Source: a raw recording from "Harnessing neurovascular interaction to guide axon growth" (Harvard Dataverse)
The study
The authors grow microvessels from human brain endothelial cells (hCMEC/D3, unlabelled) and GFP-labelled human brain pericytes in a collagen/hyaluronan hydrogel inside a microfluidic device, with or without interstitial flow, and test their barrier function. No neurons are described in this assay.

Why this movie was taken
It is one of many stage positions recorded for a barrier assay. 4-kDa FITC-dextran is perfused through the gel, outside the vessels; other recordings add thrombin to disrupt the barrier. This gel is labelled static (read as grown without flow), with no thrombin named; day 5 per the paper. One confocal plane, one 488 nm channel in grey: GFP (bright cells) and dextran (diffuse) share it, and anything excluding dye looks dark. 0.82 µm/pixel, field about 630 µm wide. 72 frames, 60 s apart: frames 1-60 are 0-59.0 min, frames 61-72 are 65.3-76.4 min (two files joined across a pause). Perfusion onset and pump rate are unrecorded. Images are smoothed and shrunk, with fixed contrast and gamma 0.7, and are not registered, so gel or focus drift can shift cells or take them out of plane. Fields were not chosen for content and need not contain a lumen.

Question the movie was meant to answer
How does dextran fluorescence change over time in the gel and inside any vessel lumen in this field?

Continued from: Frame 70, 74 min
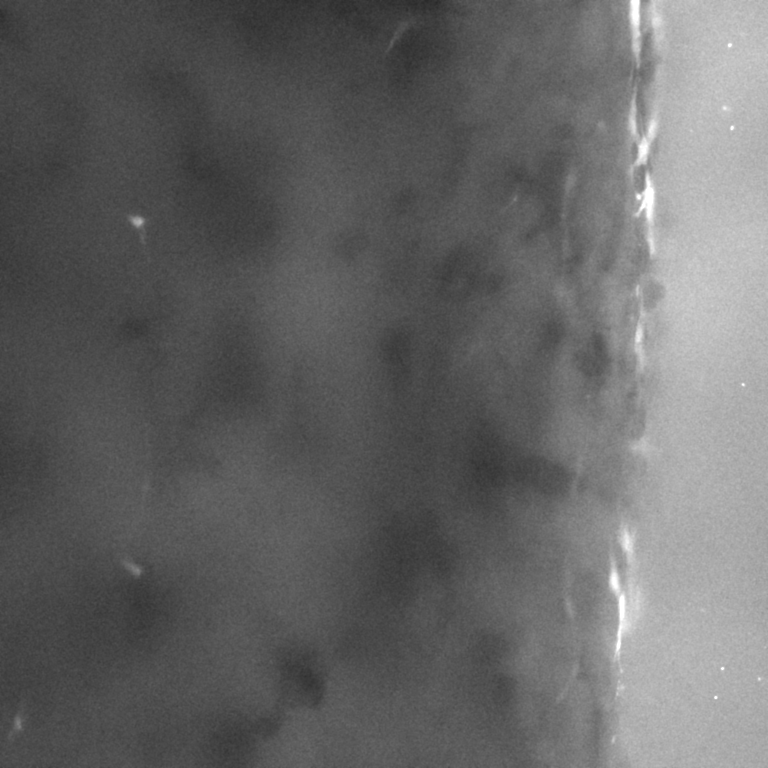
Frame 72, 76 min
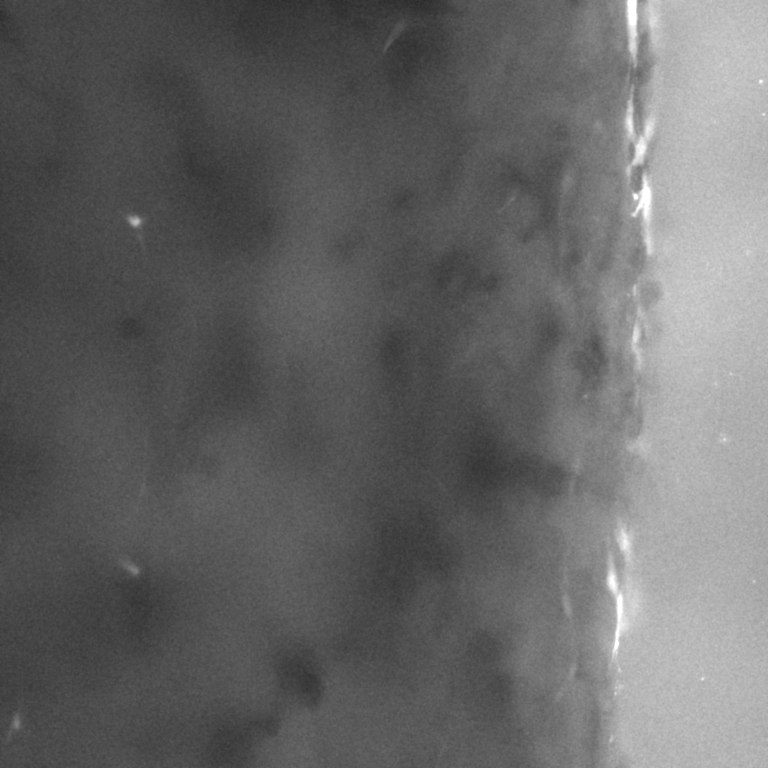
The gel has stopped advancing and sits about 2-3 µm back from the fluid, after holding still for the first minute and shifting in the second. Edge pericytes and the deep cells move back by nearly the same amount, whereas the earlier creep was steeply graded. A neighbouring field from the same recording series shifts back equally in the same minute, so displacement of the whole sample or stage explains it better than elastic recoil of the collagen/hyaluronan network. Cell shapes and spacing hold, so neither pericyte crawling nor contraction is needed.

Dextran stays at its plateau, with the edge drop and near-edge slope intact. The rounded body on the fluid side and the branched patch remain dye-poor, probably as unlabelled cells excluding dextran.

By the end of the recording, the gel has loaded with dextran but has shown no identifiable lumen, so this field does not test endothelial barrier function.

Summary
This gel models brain microvasculature: unlabelled hCMEC/D3 endothelial cells and GFP-labelled pericytes share a collagen/hyaluronan matrix, and a tight vessel should delay 4-kDa dextran entering from the gel. At 0 min dextran is mostly in a fluid space beside the gel, where long pericytes lie along the edge. By 1 min that supply is much stronger. Dye seeps inward by 6 min and reaches the far side by 13 min. Loading then slows gradually and levels off only by about 65 min, with the deep gel still much darker than the fluid to 76 min.

Meanwhile the gel stretches toward the fluid, carrying the edge pericytes roughly 70-80 µm and the deep stellate one about 20 µm. The edge slows steadily from about 4 µm/min to 0.2-0.4 µm/min, then the whole sample shifts slightly back at the end. The long pericyte fades along an unchanged course while a lower edge pericyte brightens. Loss of focus is likeliest; bleaching and retraction are not fully excluded.

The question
Partly answered. The gel part is clear: dextran is almost absent from the deep matrix at 0 min, reaches about 40% of its final brightness by 13 min, 75% by 30 min and 95% by 59 min, and is flat from 65 to 76 min. The deep gel ends at roughly a quarter to a third of the fluid's brightness. An abrupt drop at the edge and a slope over the first 100 µm or so persist; deeper gel is nearly flat but patchy. These are brightnesses, not concentrations, and the supply also changed, dipping by 6 min and then rising until about 40 min.

The lumen part is not answered. Dye-poor patches and bands brighten in step with the gel, and the ones followed stay at roughly three-quarters to four-fifths of its brightness from 21 to 76 min. None shows a wall or tubular outline, and unlabelled cells with out-of-focus dye around them would look the same. Endothelial permeability therefore cannot be measured from this field.

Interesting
1. *The matrix stretches about 17% between the deep and upper edge pericytes.* Swelling or pressure-driven creep could strain the cells and alter pericyte signalling. I am confident in the graded stretch, but not its cause. Tracking embedded beads in cell-free gels, with perfusion on and off, would test this.

2. *The drop in dextran at the gel's edge outlasts loading.* Partitioning, compacted matrix, a cell layer or fluid light over a sloping edge could cause it. Plain collagen gel hinders probes of this size very little (PMC3842966), so collagen alone is a weak explanation. I am confident it persists, but unsure why. Compare cell-free gels and several dextran sizes, take z-stacks of the edge stained for CD31 and ZO-1, and bleach dye on each side to measure recovery.

3. *A dye-poor band reaches the long pericyte, and small dye-excluding bodies sit among the edge pericytes.* These could be pericyte-endothelial contacts, possibly an out-of-focus vessel. The dye exclusion is fairly certain; the identity is a guess. Z-stacks with CD31 and a basement-membrane stain would show whether endothelium and a lumen are present.

